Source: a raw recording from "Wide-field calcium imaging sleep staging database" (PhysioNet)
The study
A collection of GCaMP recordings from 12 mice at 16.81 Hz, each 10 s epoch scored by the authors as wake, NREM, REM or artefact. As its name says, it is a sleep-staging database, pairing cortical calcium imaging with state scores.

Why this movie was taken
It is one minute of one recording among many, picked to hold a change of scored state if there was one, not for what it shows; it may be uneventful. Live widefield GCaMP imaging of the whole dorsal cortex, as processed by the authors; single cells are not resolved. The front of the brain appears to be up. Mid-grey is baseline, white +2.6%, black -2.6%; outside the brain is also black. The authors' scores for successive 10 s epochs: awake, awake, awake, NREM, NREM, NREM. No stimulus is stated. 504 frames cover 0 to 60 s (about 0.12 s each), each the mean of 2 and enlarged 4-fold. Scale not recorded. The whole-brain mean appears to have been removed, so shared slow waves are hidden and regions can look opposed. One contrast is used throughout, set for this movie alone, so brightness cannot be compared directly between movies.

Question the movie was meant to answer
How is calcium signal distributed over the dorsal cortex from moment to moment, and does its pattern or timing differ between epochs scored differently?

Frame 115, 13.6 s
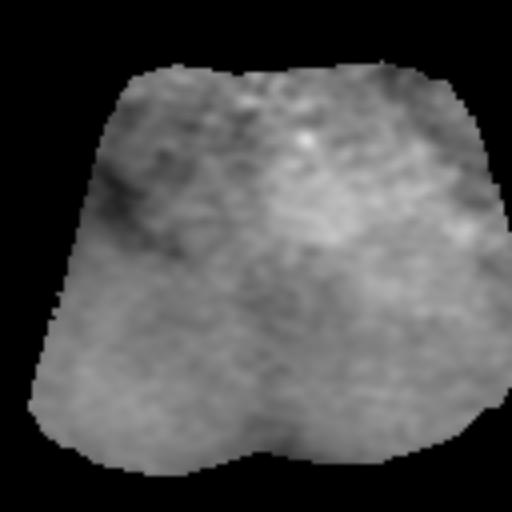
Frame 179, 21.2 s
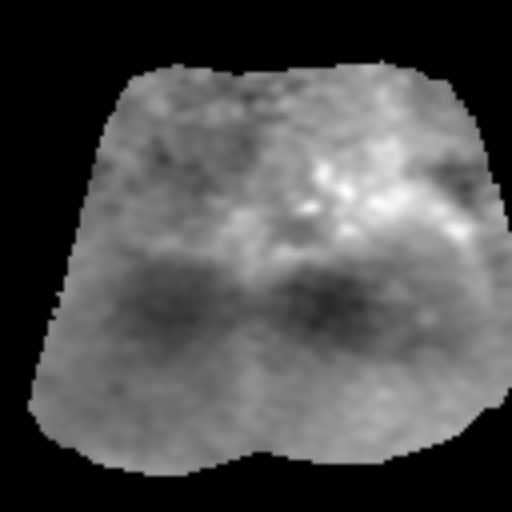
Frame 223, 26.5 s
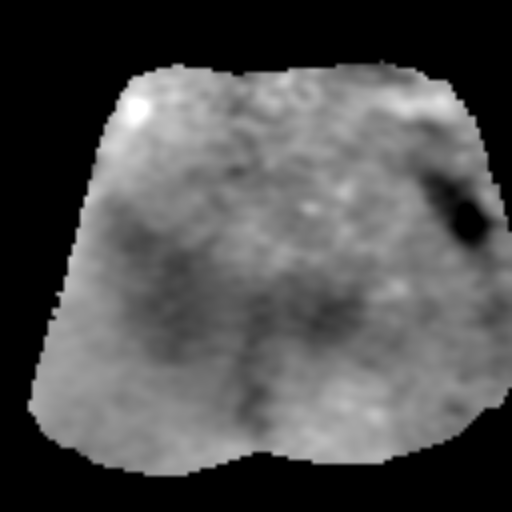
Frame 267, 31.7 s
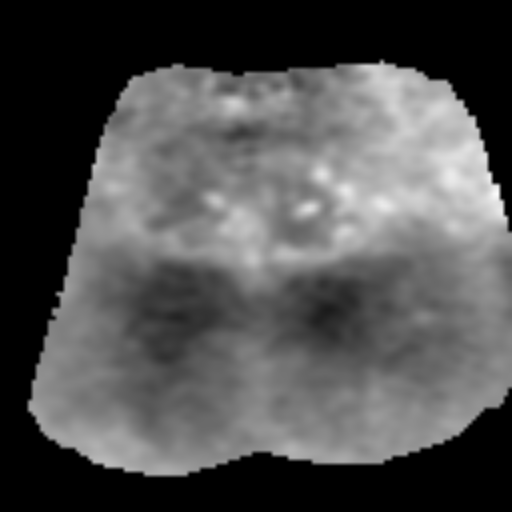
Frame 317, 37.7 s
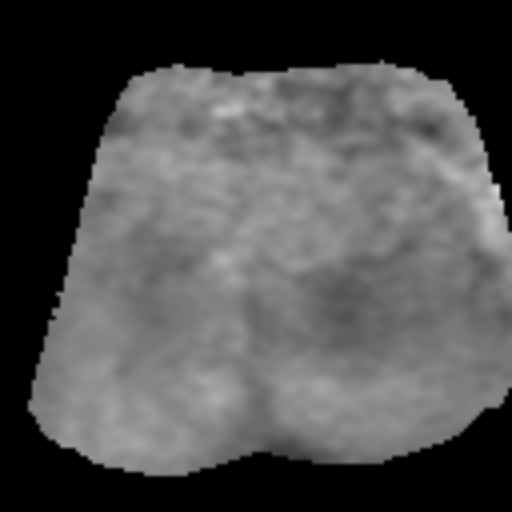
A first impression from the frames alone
Paired parietal lows return about every 2.3 to 3.7 s, at nearly the same pace across the wake-to-NREM score boundary. The low times in the notes (about 15.3, 18.4, 20.8, 23.3, 26.2, 29.1, 31.4, 34.1, 37.2 and 40.9 s) are fairly evenly spaced. They show no obvious step in interval at 30 s, although depth and duration grow. Inference: one slow cortical or arousal rhythm may already run in scored waking and be amplified, not started, at sleep onset. The times were read by eye, secondary dips exist, and temporal filtering by the authors could impose a preferred interval.

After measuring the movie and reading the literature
Parietal dips recur, but no proven shared rhythm
In one minute of one mouse, activity over both sides of the parietal cortex dips together about every 3 seconds in scored waking and scored sleep, but ordinary irregular slow fluctuations give the same average spacing, and none of five other movies shows a significant beat.

The tests that would decide the claim, the whole recording with its global mean restored, EEG, breathing and pupil, cannot be run here. On the minute available, the dips are real but a shared rhythm is not established.

Two mirror-image parietal patches repeatedly fall below the brain-wide mean while right frontal cortex rises. All 10 lows listed by the reader are matched by automatic troughs, the two sides correlate at 0.90, and the map is nearly identical in scored waking and NREM (r 0.95). Because the global mean was removed, 'low' means low relative to other cortex; the opposition itself may be made by that step.

Mean spacing is 3.03 s in waking and 3.30 s in NREM (ratio 1.09, CI 0.80-1.42), so no step is seen. That is weak evidence: a two-fold slowing would be missed 42% of the time, and random signals with the same smooth spectrum give 3.18 s. NREM intervals are 2.4 times more variable, and the reader's excerpt ends just before spacings of 1.7 and 5.5 s. Interval regularity over the minute does not beat surrogates.

Some evidence goes the other way. Power at 0.37 Hz over the minute exceeds noise (p 0.020, 0.035 and below 1/150 by three nulls), and phase is steady over a 35 s run more than noise allows (p 0.020). But neither half, nor the reader's own window, shows the peak alone, the line test fails (p 0.09), and local peaks drift to 0.12-0.25 Hz later. None of five other movies has a significant peak or phase run. Many tests were made without correction.

Troughs are deeper and wider in NREM here (both p 0.030), though not more prominent (p 0.19). The swing rises between the second and third waking epochs (0.19 to 0.34%, p 0.033), not at the score boundary (0.34 to 0.37%, p 0.39). Drowsiness ahead of a coarse 10 s score would explain this and is untested. Growth into NREM was absent in 2 of 2 other wake-to-NREM movies; a rise in the last waking epoch appeared in 1 of those 2, mainly as one upward event.

Edge-patch leakage is too small to make the dips; two-frame averaging should suppress an aliased heartbeat; a gentle author low-pass is not excluded. The nearest paper opened, PMC9653484, already reports slow opposed network alternation across states. What remains new is one unreplicated 0.37 Hz stretch. Verdict: real dips, ordinary spacing, unproven rhythm.

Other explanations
1) One true ~0.37 Hz rhythm crossing the score boundary. FOR: three spectral nulls and the phase run in 1 movie. AGAINST: 0 of 5 others, F-test p 0.09, neither half significant, frequency wanders, ROI and window chosen after viewing. About 15%.
2) A short transient quasi-rhythm at 15-35 s without lasting meaning for sleep onset. FOR: local peaks 0.33-0.37 Hz only in windows centred at 15-30 s, amplitude largest at 20-35 s. AGAINST: phase values near the same angle again at 45-50 s. About 10%.
3) Residual haemodynamics. FOR: vessel-like spots in frontal cortex; correction uncheckable. AGAINST: smooth paired parietal patches, faster than the 0.1 Hz vasomotion band of PMC7758068. About 6%.
4) Processing or artefact. Edge patches oppose the parietal band signal (r -0.72), but the compensating shift of all other pixels is SD 0.06% against 0.49%, and removing it leaves r 0.995. Global-mean removal can however produce the frontal-parietal opposition itself. Author filter: no sharp band edge and bilateral coherence 0.66-0.74 above 0.8 Hz, but a gentle low-pass is not excluded. Aliased heartbeat at 8.04 or 8.77 Hz would be cut about 13-fold by two-frame averaging (calculation, not measured). About 4%.

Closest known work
Nearest opened: PMC9653484 (passages). Same: mesoscale calcium, global signal removed, wake/NREM/REM, bilateral patterns with events of about 0.9 s, strong slow (<1 Hz) power, medial and sensorimotor networks opposed. Differs: no trough-interval comparison at the wake-to-NREM score and no 0.37 Hz parietal rhythm in the passages read. Left as new: only the unreplicated 0.37 Hz stretch in one minute.
PMC5648115 (opened in part): awake and anaesthetised GCaMP; ~1.5 Hz peak under anaesthesia absent in wakefulness (Fig 7A caption); no natural sleep.
PMC5401891 (opened in part): voltage imaging; slow waves also occur in resting wakefulness, motifs persist toward awakening; anaesthesia, 2.35 Hz events.
PMC7758068 (opened in part): head-fixed mice fall asleep often and its classifier puts drowsy transitions into 'awake'; haemodynamics and LFP.
PMC5444901: not opened, abstract only; up and down states in quiet wakefulness or NREM.

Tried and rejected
Duplicate frames (none). Edge-patch leak (too small). ROI choice: 7 of 7 box positions and sizes peak at 0.37 Hz, wake means 2.56-3.04 s, NREM 2.93-3.30 s; PC1 and PC2 peak there too, but these overlap the same signal and are not independent support. Trough counting at small prominence rejected: mean interval runs 0.7-3.3 s with threshold. The best F-test peak, 0.73 Hz (p 0.0014), is uncorrected over many frequencies. Printed p of 0.000 for nan runs in a check ignored. No correction was made across the many tests in this report, and several p values near 0.02-0.04 would not survive one.

